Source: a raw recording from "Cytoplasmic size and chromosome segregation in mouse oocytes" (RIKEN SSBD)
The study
The authors halve or double the cytoplasm of mouse oocytes, film controls alongside, and examine the spindle, chromosome alignment and anaphase entry in meiosis I.

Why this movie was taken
It is one of many recordings made to compare these conditions; its file name links it to Figure 1C. Whether this oocyte is halved, doubled or control was not recorded, nor was its stage at the first frame. Nobody chose it for what it shows. Left, confocal fluorescence, a maximum projection of 11 planes 4 µm apart: green (EGFP) is probably spindle microtubules and magenta (mCherry) probably chromosomes, both inferred. Right, transmitted light, middle plane only. Each panel is about 53 µm wide (0.119 µm per pixel), so it may not hold a whole oocyte. There are 162 frames about 5.17 min apart, 0 to 832 min; 38 are missing and black. Whole-field jumps are probably the microscope re-centring. Images are smoothed, gamma 0.8, with one fixed contrast per channel, so a weak channel can show mostly background; bleaching is uncorrected. Depth is lost in the projection.

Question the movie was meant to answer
How do the spindle and chromosomes behave over time in this oocyte, for comparison with oocytes of other cytoplasmic sizes?

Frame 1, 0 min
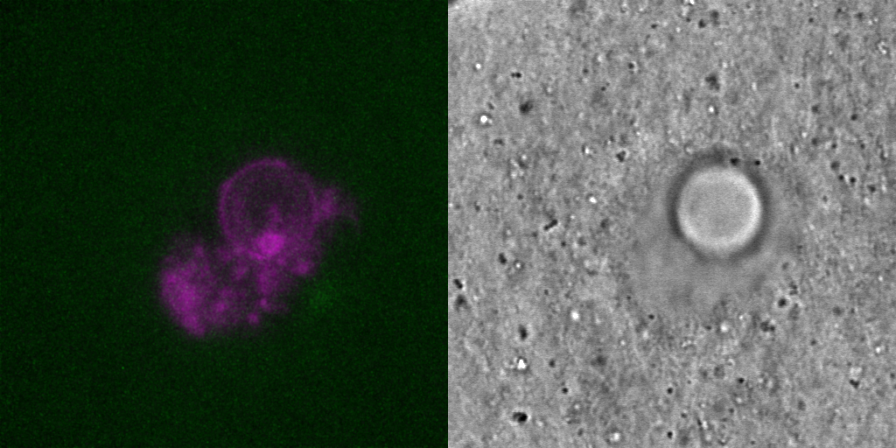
This is a mouse oocyte in prophase I arrest, or only just leaving it, with its homologous chromosomes still inside the large nucleus, the germinal vesicle. Transmitted light shows a smooth, granule-free nuclear area with a blurred border, set in granular cytoplasm and holding one refractile nucleolus of about 10 µm; the chromatin spans about 25 µm, so the nucleus is at least that wide. The probable chromosome marker rims that nucleolus, with a brighter clump at its edge, perhaps clustered centromeric heterochromatin, and further patches spread through the nucleoplasm. A chromatin rim like this is known from fully grown, transcriptionally quiet oocytes that are competent to mature. No individual chromosomes are resolved, and the nuclear border is indistinct, so I cannot say whether the envelope is fully intact.

The probable microtubule marker shows no spindle, only a faint patch near the nuclear margin that might be a microtubule-organizing centre.

In mouse oocytes generally, Cdk1 activation dissolves the envelope. Microtubules then assemble around the chromosomes without centrioles, many organizing centres sort into two poles, and bivalents align over hours before the APC/C triggers anaphase and polar body extrusion. The experiment asks how cytoplasmic volume affects this, probably by changing spindle size and diluting or concentrating nuclear factors and checkpoint signals. This oocyte's size class is unknown, and the field does not contain the whole cell.

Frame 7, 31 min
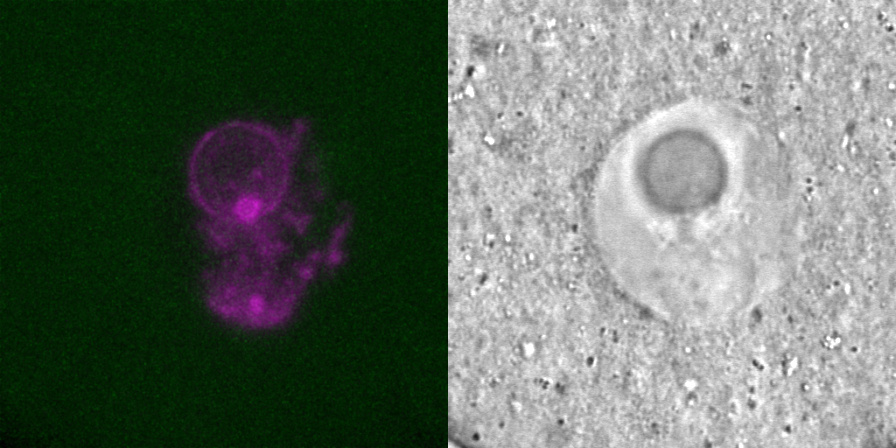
The oocyte is still in prophase I, with its germinal vesicle in place and its nucleolus intact, so germinal vesicle breakdown is not apparent at 31 min. The nuclear border is now clear, separating smooth nucleoplasm about 24-27 µm across from granular cytoplasm and probably marking the envelope. Its outline is sometimes slightly angular, perhaps from cytoskeletal forces or early loosening of the envelope.

The chromatin keeps its rim around the nucleolus, but the large patch away from it shifts around the nucleus while the bright clump stays near the nucleolar edge. Short strands separate more distinctly at one side, which might be early condensation or just a new viewing angle.

The probable microtubule marker still shows no spindle. Its faint perinuclear patch travels along the nuclear margin in the same sense as the chromatin, which suggests that the whole nucleus is turning with an organizing centre attached, although rolling of the oocyte would look similar. The patch has dimmed toward background by 31 min, as expected if it moves in depth.

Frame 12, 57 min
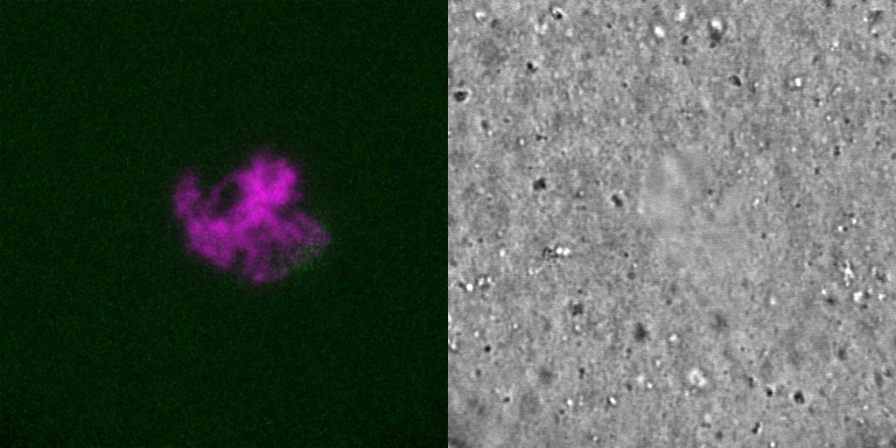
The oocyte has undergone germinal vesicle breakdown and resumed meiosis I, between 41 and 57 min. At 41 min the nuclear border and nucleolus were still present, much as before; a small vacuole-like spot at the nucleolar edge had been there at some focal depths since the first 20 min, so it does not mark the start of disassembly. By 57 min both are gone, and granular cytoplasm surrounds only a small smooth remnant. A focus shift alone is unlikely, because the chromatin rim has also vanished from the projection. Rising Cdk1 activity probably drove this by phosphorylating lamins, nuclear pore and nucleolar proteins.

The chromatin has drawn from a roughly 25 µm spread into a brighter, lumpy mass about 16-18 µm across, consistent with condensation and gathering. Individual bivalents are unresolved; a small gap may be where nucleolar material was.

The probable microtubule marker stays faint at one chromatin edge, on the same side of the nucleus as the earlier patch, which strengthens the organizing-centre reading. No spindle is visible yet.

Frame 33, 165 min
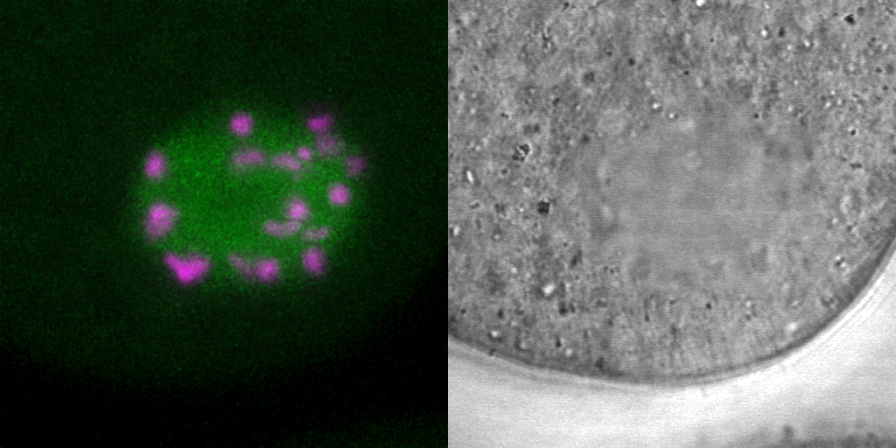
The oocyte is in prometaphase I, building its acentrosomal spindle around individualizing chromosomes. At 72 min the chromatin was more compact, about 16 × 12 µm, with probable microtubules at opposite edges, suggesting more than one organizing centre. By 93 min they filled the spaces between separating chromosomes, and by 114 min formed a roughly 23 µm ball. Ran-GTP near chromatin and organizing centres probably drive this, as known in mouse oocytes.

The chromosomes, probably bivalents, spread through and around the ball, mostly toward its periphery, consistent with kinesins pushing their arms outward. From 145 min some stretch along one axis, and by 165 min the ball is slightly oval, about 28 × 23 µm. Bipolar pulling may be starting, though poles are not focused and no plate exists. The matching smooth zone shows the assembly excluding granules.

The cortex also lies closer, about 22 µm from the spindle centre against 35 µm at 72 min, mostly by 114 min; migration, rotation or focus could explain this.

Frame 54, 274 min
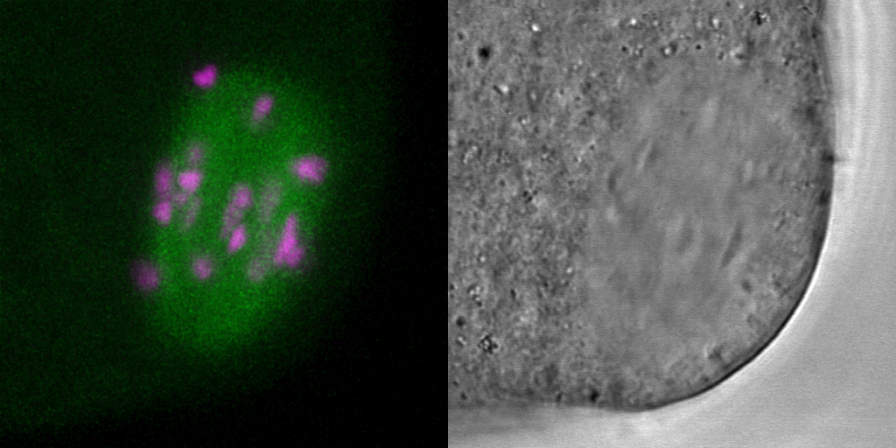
The oocyte is turning its microtubule ball into a bipolar, barrel-shaped spindle and has begun to congress its chromosomes. By 217 min the probable microtubule marker spans about 35 × 20 µm, against 28 × 23 µm at 165 min, and the length then stays roughly steady. In mouse oocytes, kinesin-5 and organizing-centre sorting drive such elongation (PMC12457643); that is probably the case here. The ends remain broad.

Chromosome movement lags behind. At 217-238 min the chromosomes still line the spindle's sides and reach toward one pole. By 258-274 min most occupy a broad central band, many stretched along the spindle axis, as expected for bivalents whose homologous kinetochores are pulled toward opposite poles. At least two remain toward one pole and another lies at the spindle's side, so this is still prometaphase, without a tight plate or anaphase.

The spindle axis and neighbouring cortex turn together, suggesting that the oocyte rolled. The spindle fills a cortical bulge, with its centre about 16-17 µm from the surface. Its flank runs alongside the cortex, and one end also faces cortex only about 6 µm away.

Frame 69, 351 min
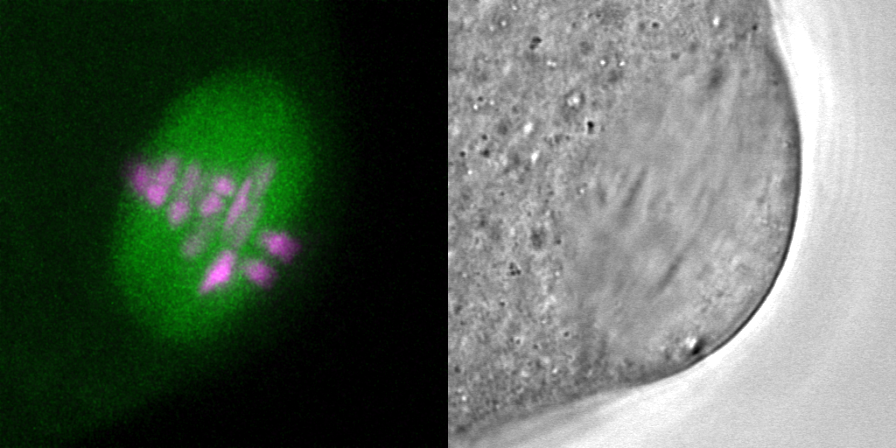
The oocyte has congressed nearly all its bivalents to the spindle equator, taking it into late prometaphase or near metaphase I roughly 5 h after germinal vesicle breakdown. Chromosomes near one pole at 274 min move inward from about 290 min, shrinking their spread along the axis from about 26 µm to 13 µm at 310 min. Kinetochore attachment and chromokinesin force on the arms probably drive this.

Alignment does not tighten steadily. The band is narrowest at about 12 µm at 315 min, then broadens to about 16 µm by 351 min, when one or two bivalents sit off-line toward the opposite pole, perhaps oscillating or still correcting attachments. By 351 min the band crosses the spindle at right angles, many bivalents stretched along its axis, as expected under opposing pulls. There is no anaphase.

The spindle stays about 33 × 21 µm while its marker brightens, from denser microtubules or more reporter, though the chromosome marker brightens too, so part may be imaging depth. The spindle has come no nearer the cortex overall.

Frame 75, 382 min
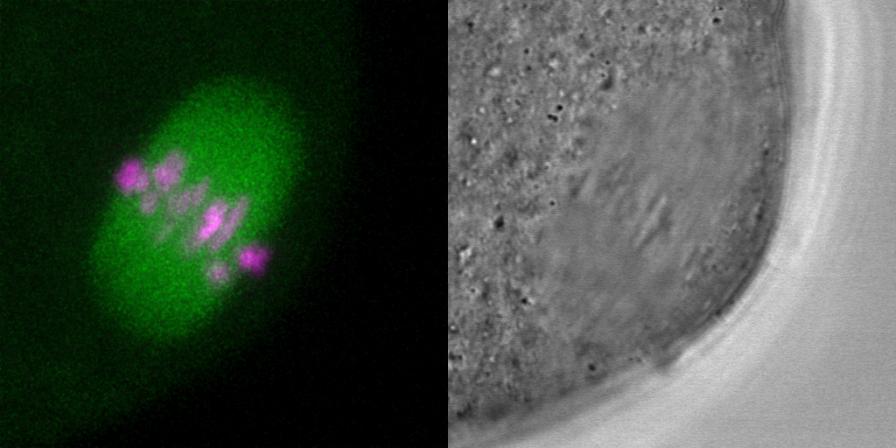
The oocyte is finishing congression and looks close to metaphase I about 5.5 h after germinal vesicle breakdown, with no anaphase. A bright, stretched bivalent displaced toward one pole at 351 min rejoins the band from 357 min. One compact chromosome at the spindle's flank strays poleward at 367 min, but none lies so far out by 382 min. That supports my reading of oscillation or attachment correction, though identity across the missing frames is uncertain. The band now spans about 10.5 µm along the axis, against 12.5 µm at 367 min and 16 µm at 351 min.

Many bivalents remain elongated along the axis, consistent with their homologous kinetochores being pulled oppositely while arm cohesion resists. The outermost ones look rounder, perhaps because they are seen end-on or are under less tension. Persisting checkpoint signals or incomplete APC/C activation could explain the delay.

The spindle keeps its size, about 33 × 20 µm, with broad ends, and tilts slightly without approaching the cortex. The cortical bulge looks flatter, which focus may partly explain.

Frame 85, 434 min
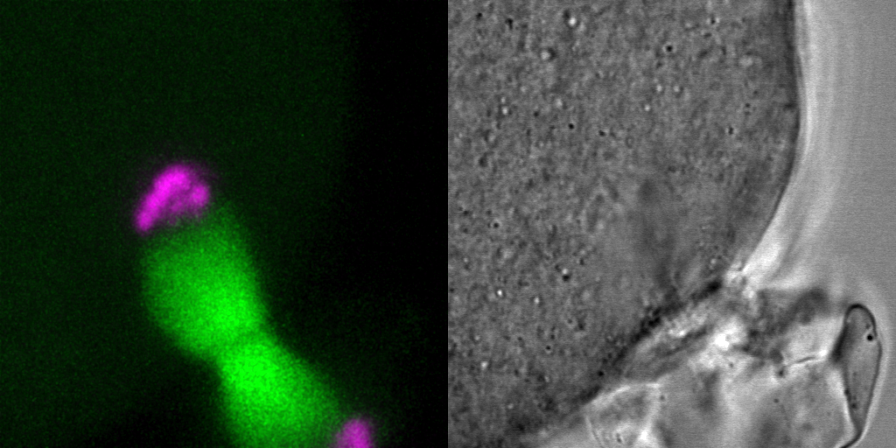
The oocyte has entered anaphase I and is now dividing to form its first polar body. Its bivalents were more closely aligned at 398 min than at any earlier time: the band spanned about 12 µm along the axis at 393 min, with two or three chromosomes off-line, but about 10 µm at 398 min, with only one or two. Homologues separated between 398 and 408 min, about 6 h after germinal vesicle breakdown, probably as APC/C activation freed separase to cut arm cohesin.

By 408 min the sets lie about 21-23 µm apart with no obvious laggards, and the spindle has elongated from about 32 to 42 µm. By 419 min they are about 33 µm apart with little microtubule signal poleward of them, so both poleward movement and elongation contributed.

The interpolar microtubules then brighten, with a dark midline that is probably antiparallel overlap where midzone proteins exclude the reporter. Beside it the cortex furrows at 408 min. A pale, folded polar body emerges, and by 434 min constriction, probably actomyosin, has pinched the midzone to about 6-7 µm. The spindle has swung through the furrow, with one compacted set in the oocyte and the other outward.

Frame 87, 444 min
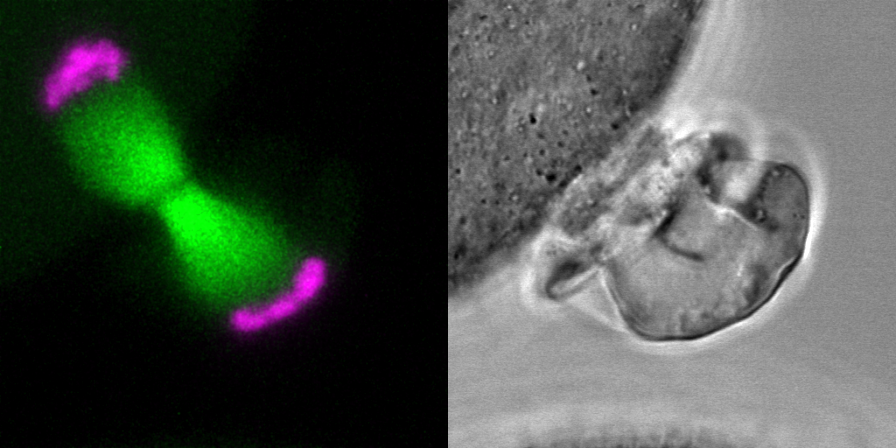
The oocyte is in late anaphase or telophase I, narrowing its connection to the first polar body without cutting it. The microtubule waist now measures about 4–5 µm, against roughly 6 µm at 434 min, and lies at the border between oocyte and polar body, as expected if an actomyosin ring is bundling the midzone. The marker stays brightest beside the waist, most strongly on the polar-body side, and a dark midline persists, still consistent with antiparallel overlap.

The chromosome sets remain about 36 µm apart, so spindle elongation has probably almost stopped while constriction continues; the view has re-centred. The polar-body set forms a thin, curved plate about 12 µm long against the far cortex, while the oocyte's set is a lumpier cap about 18 µm inside the cell. No chromatin trails in the midzone.

The polar body, now wholly in view, is folded, roughly 25 µm across and far less granular than the oocyte, perhaps because the spindle excluded organelles and vesicles.

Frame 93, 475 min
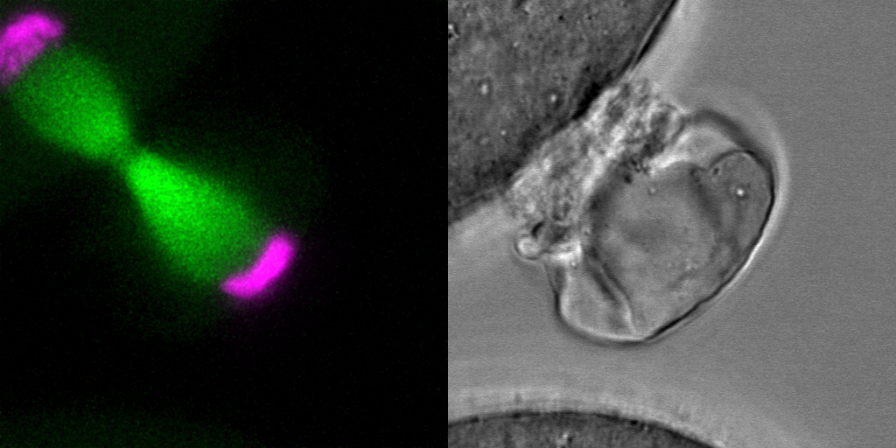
The oocyte is completing telophase I without yet severing its link to the first polar body. The microtubule waist thins from about 5 µm to a little under 4 µm by 465 min and then holds, and a narrow gap still divides the two halves. Cortical constriction is probably compacting the interpolar bundles, but a continuous cytoplasmic bridge may remain; abscission is not visible.

The polar-body chromosomes contract steadily along their plate, from about 13 µm at 444 min to 10.5 µm at 465 min and just under 10 µm at 475 min, and thicken slightly. Neighbouring chromosomes are probably clustering as separating forces fade; a changing tilt could contribute. The sets lie about 39 µm apart, against 36 µm, so slight elongation continues, although the oocyte's set now leaves the field.

Microtubules on the oocyte side narrow and dim while the polar-body side stays brighter, suggesting unequal disassembly rather than bleaching alone, though depth may contribute. The polar body's clear lobes keep changing shape around a rounder body, probably through cortical blebbing.

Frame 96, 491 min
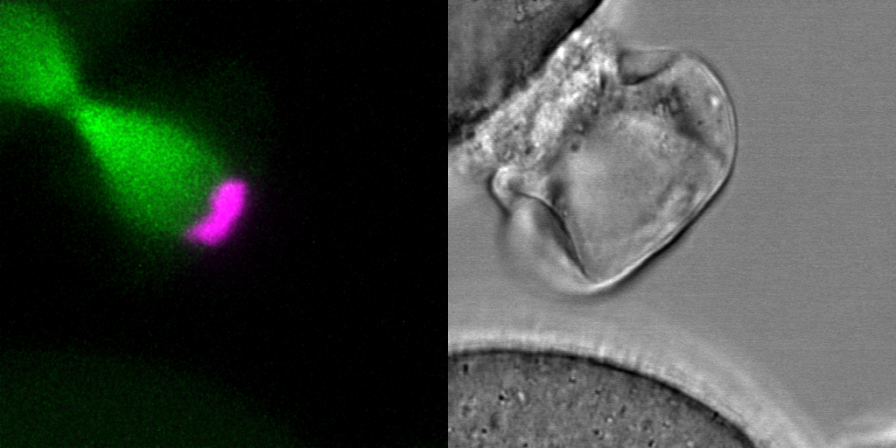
The polar-body half of the division still looks like telophase I, and the cells remain joined by a microtubule waist about 3.5 µm wide; the oocyte's own chromosomes have left the field, so their stage cannot be judged. That width is scarcely smaller than at 475 min, so fast constriction has probably given way to a slower midbody-like stage. No cut is visible, and the waist lies beside rough, probably folded membrane between the two cells.

The spindle half in the polar body is loosening: its marker, concentrated near the waist at 475 min, is dimmer and more even by 491 min, and the cone spreads wider. Bundles are probably splaying or depolymerizing as Cdk1 activity stays low, although tilt could contribute. The midline gap is also less distinct, perhaps only because of the angle.

The polar-body chromosomes stay about 21–22 µm from the waist, so poleward movement on this side has stopped. Their plate, about 9-10 µm long, bends without the swelling expected of nuclear reformation. The polar body's lobes still swell and flatten, supporting continued cortical blebbing.

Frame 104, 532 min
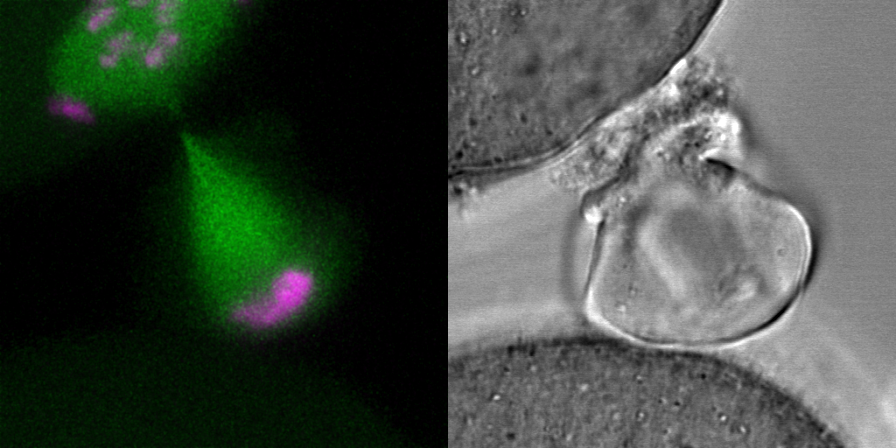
The oocyte has left telophase I and is building its meiosis II spindle, while its polar body keeps the old half-spindle. At 532 min its chromosomes lie as separate small bodies in and around a broad microtubule mass, at least 22 µm across, beside the division site. Some are only about 7 µm from the old waist, whereas the telophase set was a cap about 18 µm inside. Rebounding Cdk1 activity probably drives this entry into prometaphase II without an interphase nucleus, as is known in mouse oocytes. Separate chromosomes are first visible at 517 min, so the change began while they were out of view.

The microtubule link fades and leaves a gap of about 3 µm by 532 min, still crossed by weak signal. The midzone has probably disassembled in large part, but abscission is not shown; in other mouse oocytes midbody arms persist into metaphase II (PMC10654508).

In the polar body, the microtubule cone dims but persists. Its chromosomes stay one curved clump, which becomes dimmer and less uniform; they may be loosening, though tilt or bleaching could contribute.

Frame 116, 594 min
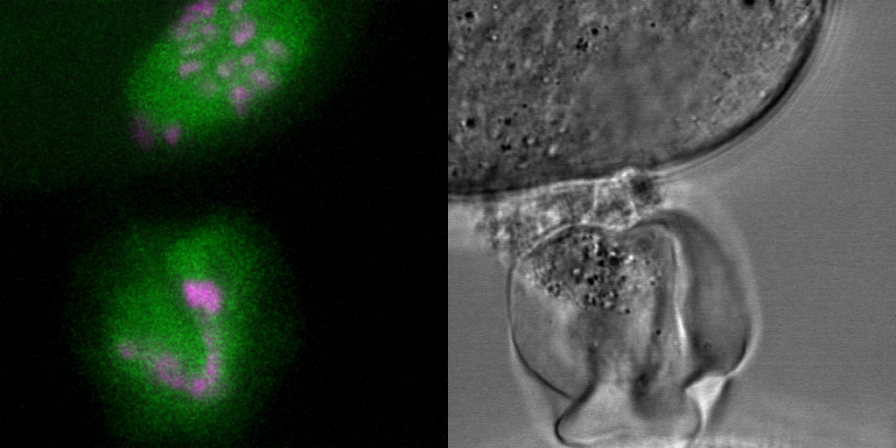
The polar body is dismantling its inherited half-spindle, while the oocyte keeps building a meiosis II spindle. The microtubule cone bends by 563 min and its sharp apex disappears by 594 min, leaving diffuse marker on both sides of the chromosomes and a gap of about 9 µm from the oocyte's microtubules. Most of the midzone link has gone, but a faint thread still marks the former apex, most visibly at 563-584 min, so a midbody arm may remain and membrane abscission is unproven.

As the cone is lost, the polar-body chromosomes open from a 10 µm clump into a bent, beaded chain about 20 µm long, with one bright cluster at its end. They are probably individualizing as microtubules reorganize, perhaps under residual meiotic activity, although flow from the still-deforming cell could stretch them. This strengthens my loosening reading and argues against nuclear reformation.

In the oocyte, the visible microtubule mass looks oval, lying roughly along the nearby cortex. Chromosomes, probably dyads, remain scattered without a plate, still prometaphase II. One or two stay near one end throughout, suggesting delayed congression. The mass leaves part of the field, so its poles remain uncertain.

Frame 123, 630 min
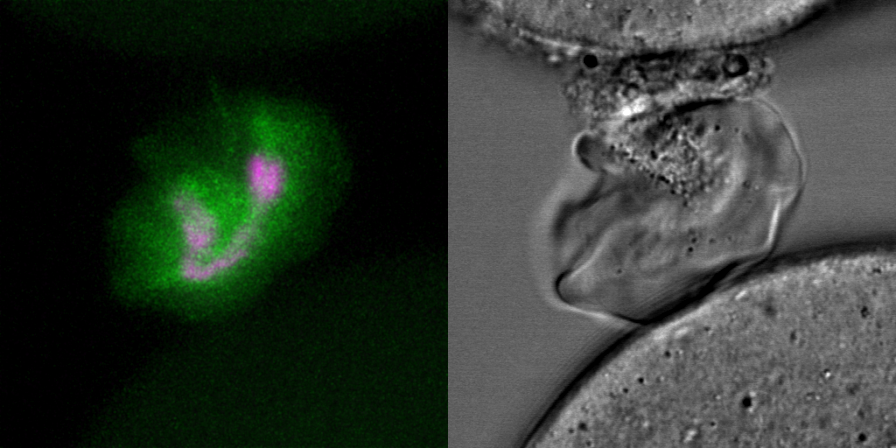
The polar body's chromosomes look more like a continuous ribbon than separate beads, and they are not spreading further: the V stays about 22 µm long. The chromatin signal dips around 600-620 min and has recovered by 630 min, so this looks more like changing depth or tilt than steady loosening; no rounded nucleus has formed. The end cluster becomes a softer oval, about 4-5 × 6 µm, mostly by 605 min.

The microtubule marker gathers more clearly in the hollow of the V, from about 1.8 to 2.3 times the cell's typical level, and beside the end cluster, perhaps as microtubules reassemble around chromatin, without forming a bipolar spindle. A faint thread about 5 µm long, clearest at 615-630 min, reaches toward the oocyte. It may be a remaining midbody arm or a protrusion.

The polar body and its chromatin turn together, and the body flattens against another large granular cell, probably a neighbouring oocyte. The oocyte's meiosis II chromosomes remain scattered at 599 min, then its spindle leaves view.

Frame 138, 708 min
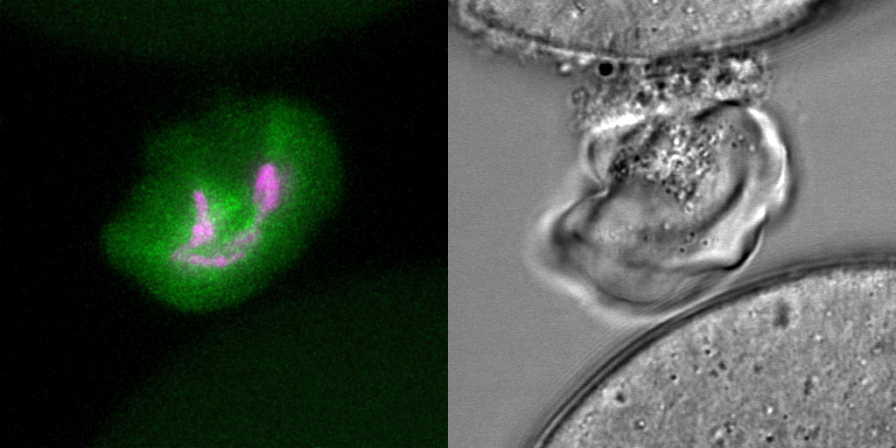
The polar body keeps its chromatin as a condensed, V-shaped ribbon about five hours after anaphase I, with neither a rounded nucleus nor a bipolar spindle. The ribbon sharpens by 641 min, blurs by 682 min and is crisp and knotted by 708 min, so depth or focus probably causes much of its changing texture. The oval end cluster narrows to roughly 3 × 6 µm, through compaction or turning.

The microtubule marker stays enriched in the hollow of the V, about 2.3-2.5 times the cell's typical level, and in a streak running from the end cluster toward the cortex. These are perhaps a few chromatin-associated microtubules amid a diffuse pool that is probably mostly unassembled reporter. The thread toward the oocyte fades from 636 min to at most a short stub, still discernible near 661-677 min, so it has retracted or moved partly out of the imaged depth.

The polar body becomes slightly more convex and its projected area falls by about 6%, while a narrow gap opens toward the neighbouring cell by 708 min, probably as its cortex relaxes or shifts. Granules stay clustered toward the former division site. The oocyte's meiosis II spindle is out of view, so its alignment cannot be judged.

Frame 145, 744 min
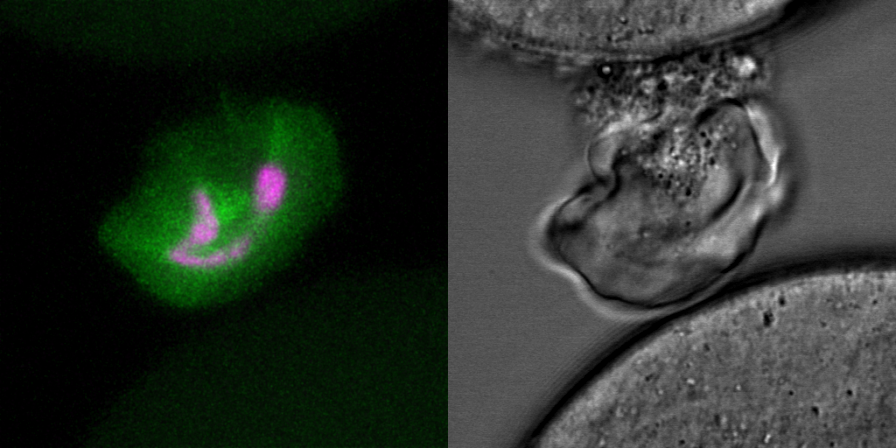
The polar body changes little and still holds its chromatin as a bent, compact ribbon, now more than 5.5 h after anaphase I. The end cluster rounds to about 4 µm by 723 min, then looks slightly oval again at 744 min, and the ribbon blurs before partly sharpening. These reversals suggest changing tilt or depth more than steady decondensation, and no rounded nucleus has formed.

The microtubule marker remains enriched in the hollow of the V without forming a bipolar spindle, so any microtubules kept there by the chromatin are probably few. A faint thread again projects clearly from the polar body's oocyte-facing edge at 744 min. It leaves from the same part of that edge as before, so it is probably the earlier one drifting back into the imaged depth, although it could be a new protrusion; either way, it does not settle abscission.

The cell outline sharpens in transmitted light mainly through focus, and the outline of the fluorescent pool barely changes. The oocyte's meiosis II spindle remains out of view.

